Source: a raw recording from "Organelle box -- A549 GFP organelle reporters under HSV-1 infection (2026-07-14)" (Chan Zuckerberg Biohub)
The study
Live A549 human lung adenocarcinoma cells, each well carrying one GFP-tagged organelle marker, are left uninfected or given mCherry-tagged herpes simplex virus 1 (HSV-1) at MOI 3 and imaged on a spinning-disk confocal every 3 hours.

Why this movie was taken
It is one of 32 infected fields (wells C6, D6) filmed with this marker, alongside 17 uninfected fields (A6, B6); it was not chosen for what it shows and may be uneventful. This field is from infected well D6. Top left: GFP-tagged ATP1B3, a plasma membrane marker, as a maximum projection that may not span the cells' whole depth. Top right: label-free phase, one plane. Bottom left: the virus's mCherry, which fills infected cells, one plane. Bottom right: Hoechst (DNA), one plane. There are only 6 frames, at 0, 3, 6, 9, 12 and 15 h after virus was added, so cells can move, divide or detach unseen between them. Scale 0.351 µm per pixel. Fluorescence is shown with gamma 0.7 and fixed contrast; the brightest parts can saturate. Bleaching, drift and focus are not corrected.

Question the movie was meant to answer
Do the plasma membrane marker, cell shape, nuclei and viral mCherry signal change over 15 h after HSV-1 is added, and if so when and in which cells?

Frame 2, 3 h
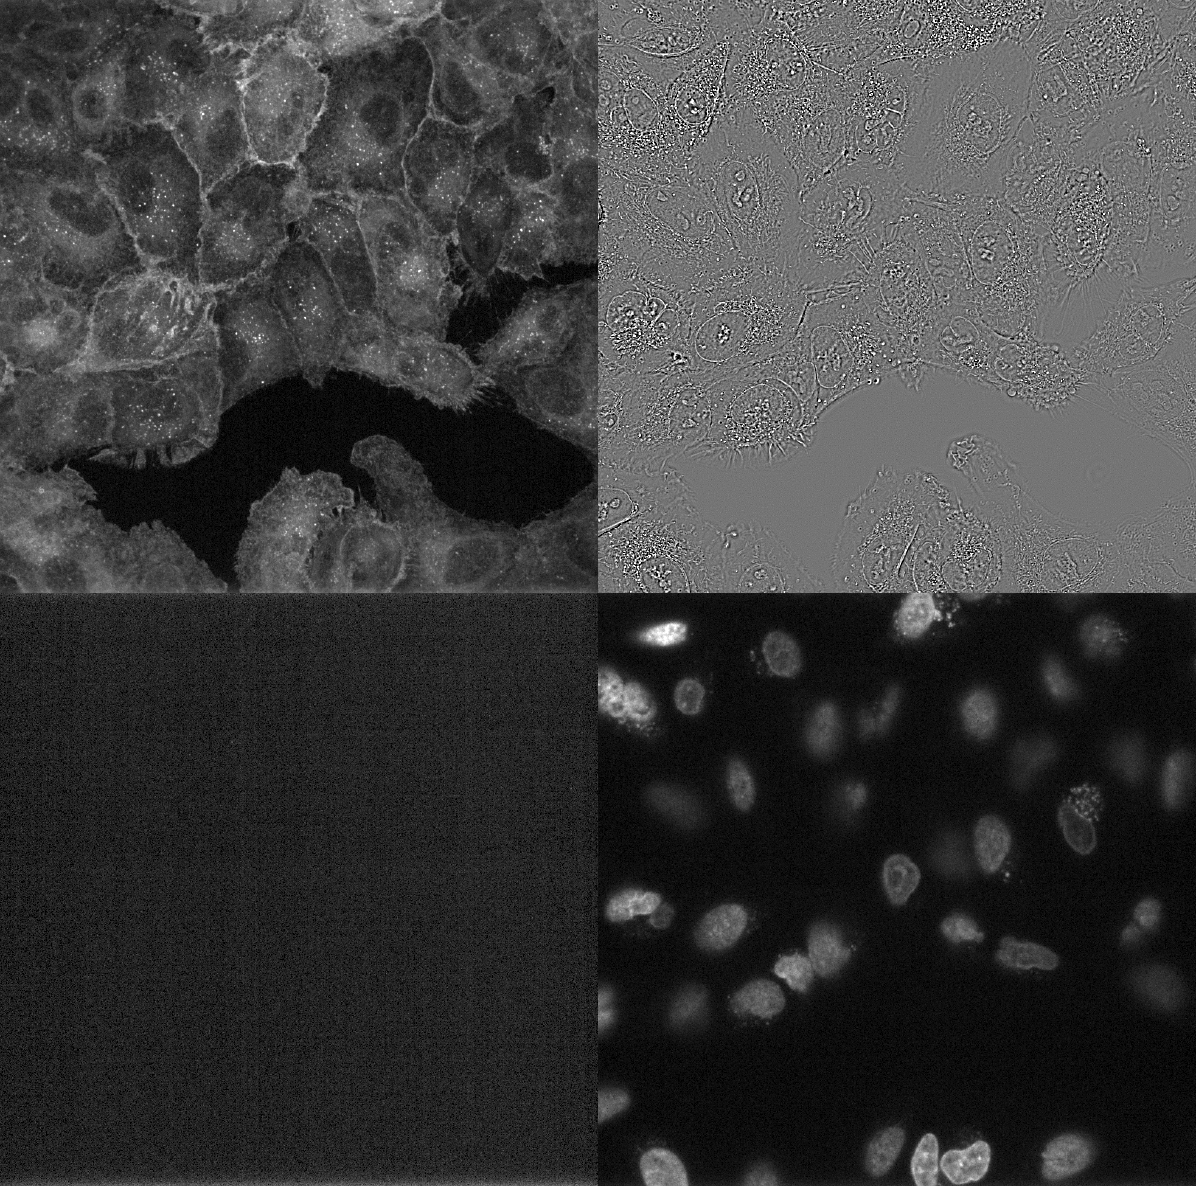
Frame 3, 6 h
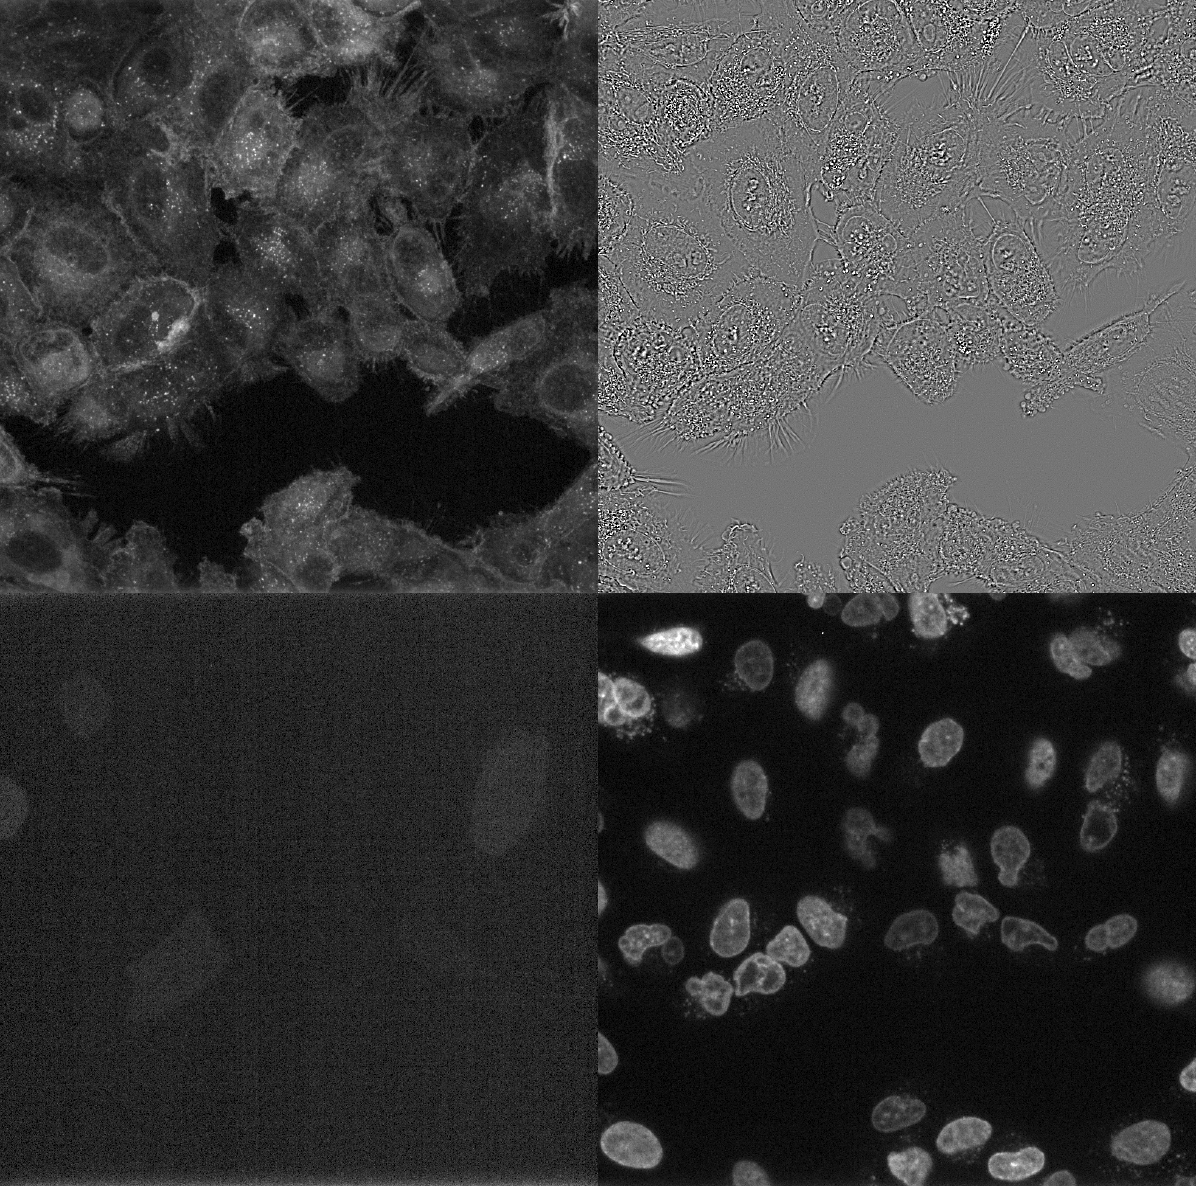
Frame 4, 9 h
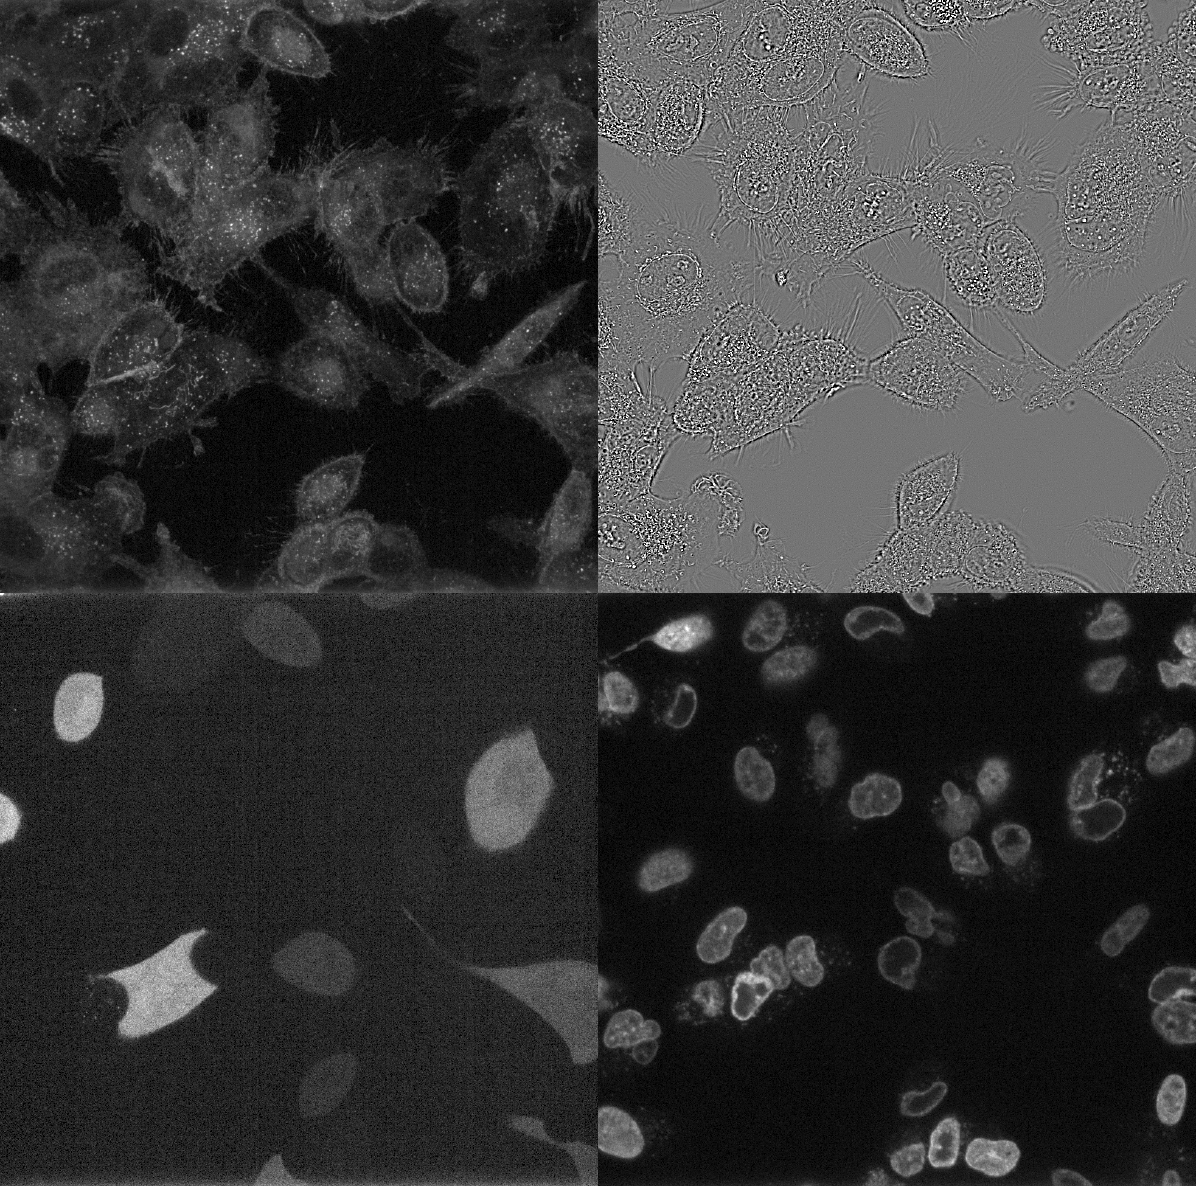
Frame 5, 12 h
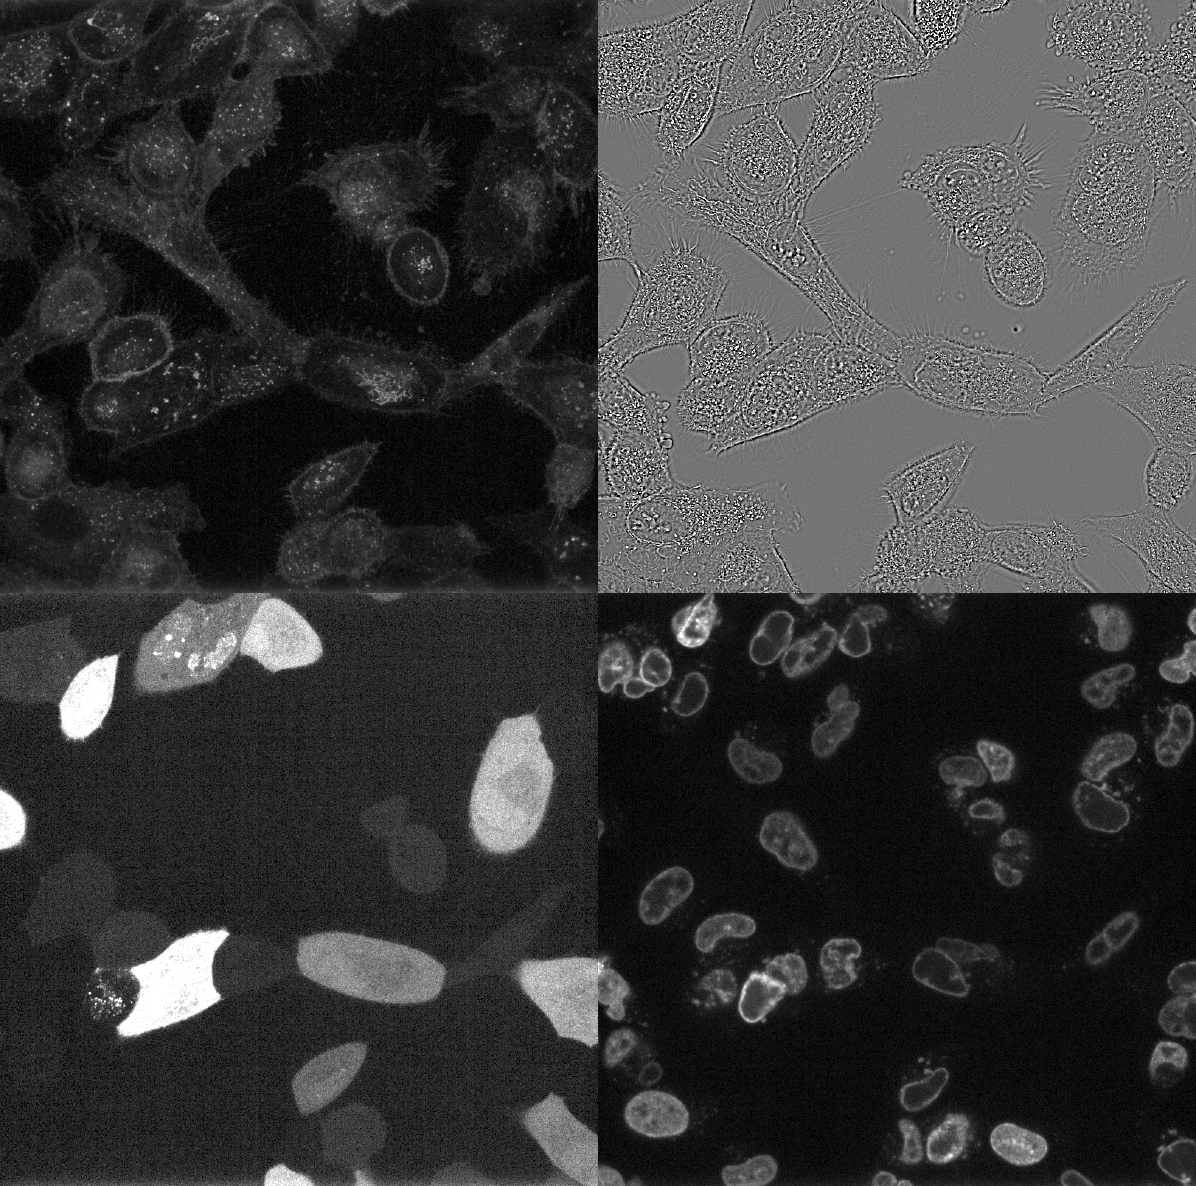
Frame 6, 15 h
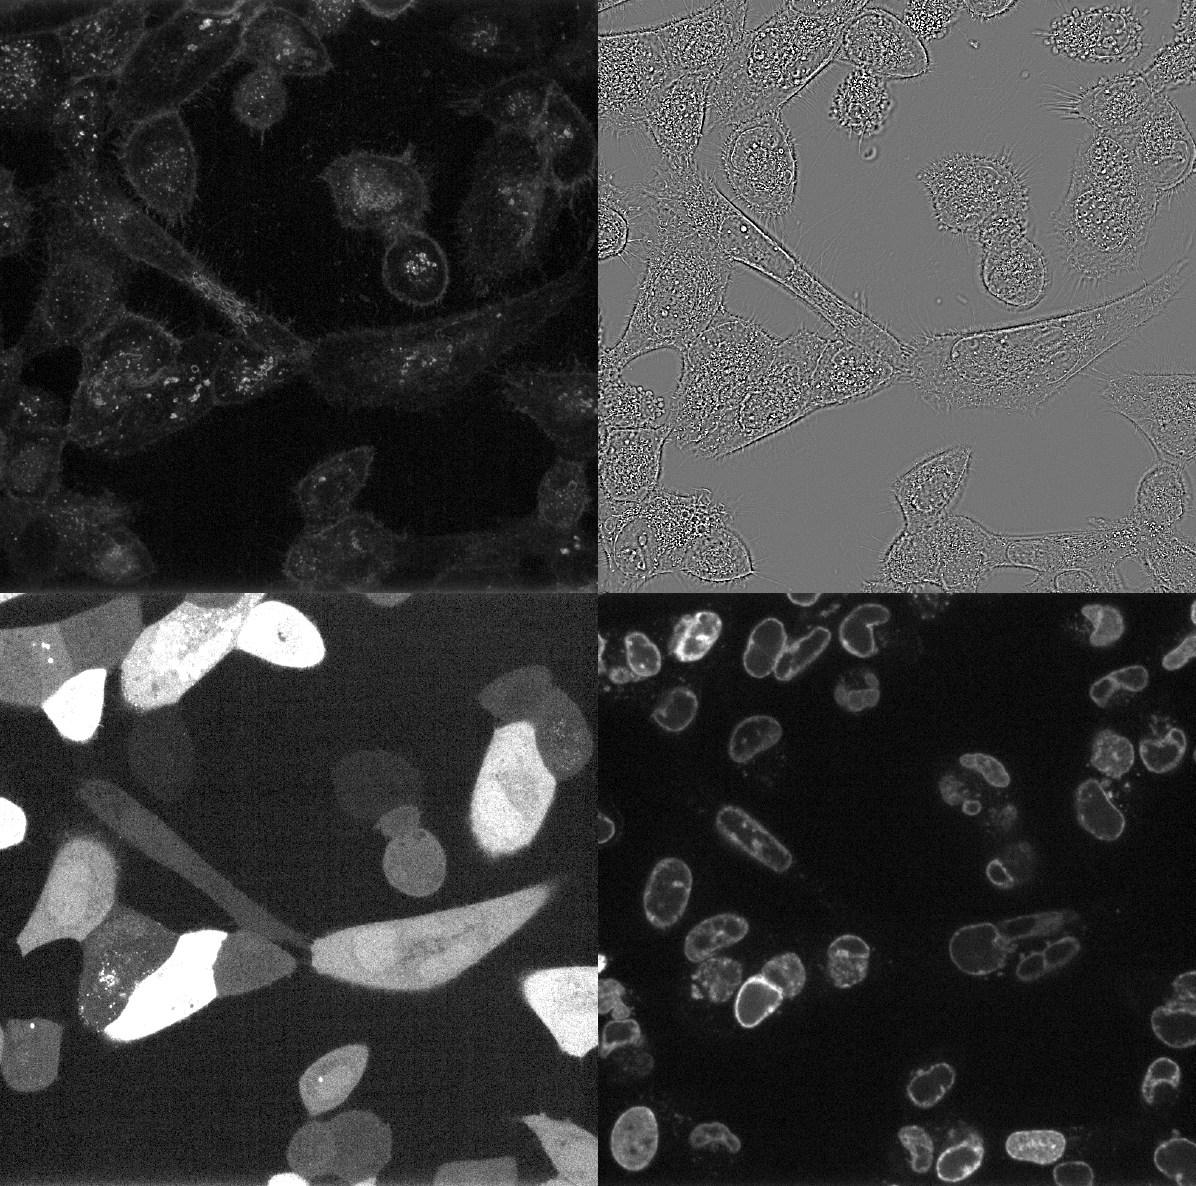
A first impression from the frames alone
Stepwise cell fusion builds a probable three-cell syncytium. Seen: a compact expresser and a dark neighbour at 9 h are replaced at 12 h by one body about twice the positive area, with even mCherry, both sets of nuclei and no ATP1B3 boundary. By 15 h this body and the faint spindle form one elongated body whose area is close to their sum. Known: HSV-1 gB, gD and gH/gL at the cell surface can fuse cells. Inference: an infected cell recruits dark or weakly positive cells one at a time, so a cell can become reporter-positive by sharing cytoplasm rather than by its own expression, which would bias per-cell onset times. Overlap or movement unseen between 3 h frames remains possible.

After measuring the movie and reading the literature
Three infected cells probably merge into one
In one of the four infected fields examined, three neighbouring herpes-infected lung cells appear to become one body with all their nuclei over six hours, but the merging itself could not be tested directly.

The decisive tests cannot be run here: no continuity test, no mCherry z-stack, nothing between 3 h frames and no fusion block. The claim is therefore limited to one body, with two apparent mergers, in 1 of 4 infected fields.

What is seen is clear. At 9 h an mCherry-positive oval cell (509 µm²) touches a neighbour with lobed nuclei and no measurable mCherry. At 12 h a single evenly filled body of 1,016 µm² holds both nuclear sets. A faint spindle beside it (487 µm²) is divided from it by an eight-fold step. At 15 h one smooth body of 1,735 µm², 1.15 times the 12 h sum, contains the large nucleus, the lobed nuclei and a joined pair matching the spindle's, at levels of 404-511. The best reading is sequential fusion, about 60% for both steps.

Several results weaken it. Matching mCherry is not enough: in C6_12 a pair went from 39 and 85 to 167 and 143, yet ATP1B3 and phase borders remain between them. I had counted this as a repeat and withdraw it, leaving 0 of 3. One separate cell in the main field rose from 39 to 496 in three hours. The missing ATP1B3 line means little, because the 12 h contact, plainly two compartments, shows no clear GFP peak either. An automatic count found 0 of 46 stepped nuclear pairs equalised over 9-12 h and 5 of 60 over 12-15 h, but it listed neither claimed merger, so it cannot measure fusion frequency.

What still favours fusion in the main field is that cell outlines, not just levels, become one, and that nuclei and area add. A retained contact in the same field keeps its step, 943 (clipped) against 167. Overlap remains the chief rival. The GFP maximum projection could hide a border or superimpose cells, and the single mCherry plane could miss a cell above; gamma and saturation do not explain the body, which is unclipped.

The mechanism is untested. Spread of the reporter by sharing is plausible for the first, dark partner (Hoechst edge/centre 0.85, no ring). It is not the whole story for the spindle, already faintly positive with ringed chromatin at 12 h.

HSV-1 fusion is established. The nearest opened paper, PMC5962101, calls it rare in HSV-1 infection and counts drug-induced syncytia in fixed Vero cells; PMC4431828 shows bulk protein transfer from alphaherpesvirus-infected cells. Across eight searches I found no live stepwise merger in A549. This would be a single probable new example of a known process.

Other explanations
1. Overlap or unseen crawling (20% second step, 25% first). For: 3 h gaps, one mCherry plane. Against: even mCherry, additive area, smooth single outline, and no second cell outline in phase; the inner phase contour follows the nuclear cluster.
2. Independent expression catching up while the cells stay apart (10-15%). For: C6_12 and the 39 to 496 cell show it happens. Against: in the main field the cell outline itself changes to one body, and no phase border is seen, whereas C6_12 keeps one.
3. One old multinucleate cell (about 3%). For: lobed and paired nuclei in uninfected fields. Against: separate bodies at 9 and 12 h.
4. Narrow bridge rather than full fusion (about 5%). Not excluded.
5. Display or saturation (<2%). Body below clipping.

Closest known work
Nearest: PMC5962101 (passages opened): HSV-1 fusion needs gB, gD, gH/gL, 'rarely occurs' in HSV-1 infections, and wild type forms syncytia with salubrinal. Same: HSV-1 syncytia. Differs: Vero, fixed ZO-1/DAPI counts at 12-18 h, not single live mergers.
PMC4431828 (passages opened): alphaherpesvirus-infected cells pass fluorescent protein in bulk to axons; VZV fusion with neurons by time-lapse and FRAP, similar transfer for HSV-1. Closest to the sharing idea; different cells, mainly VZV.
PMC10675736 (passages opened): strain-dependent HSV-1 syncytia, Vero, fixed at 24 h, MOI 0.01.
PMC12499918 (passages opened): syncytial variants in Vero.
PMC7948757 (passages opened): HSV-1 stage reporter; the words searched returned no cell-cell fusion passage.
Left as new: only a probable live example in A549 of one cell joining neighbours in sequence.

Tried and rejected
C6_12, first counted as a clear repeat, was withdrawn when closer views showed a retained ATP1B3 and phase border. D6_3 not counted: its right-hand cell keeps a step (89 v 407) while its lower cell rose 59 to 242, above the middle cell, which gives no clean reading. A second possible merger in the main field near (130,370) keeps a GFP arc. Level jumps and the missing ATP1B3 line were rejected as proof. The automatic pair test missed the claimed cases, and the first low-threshold segmentation merged background.

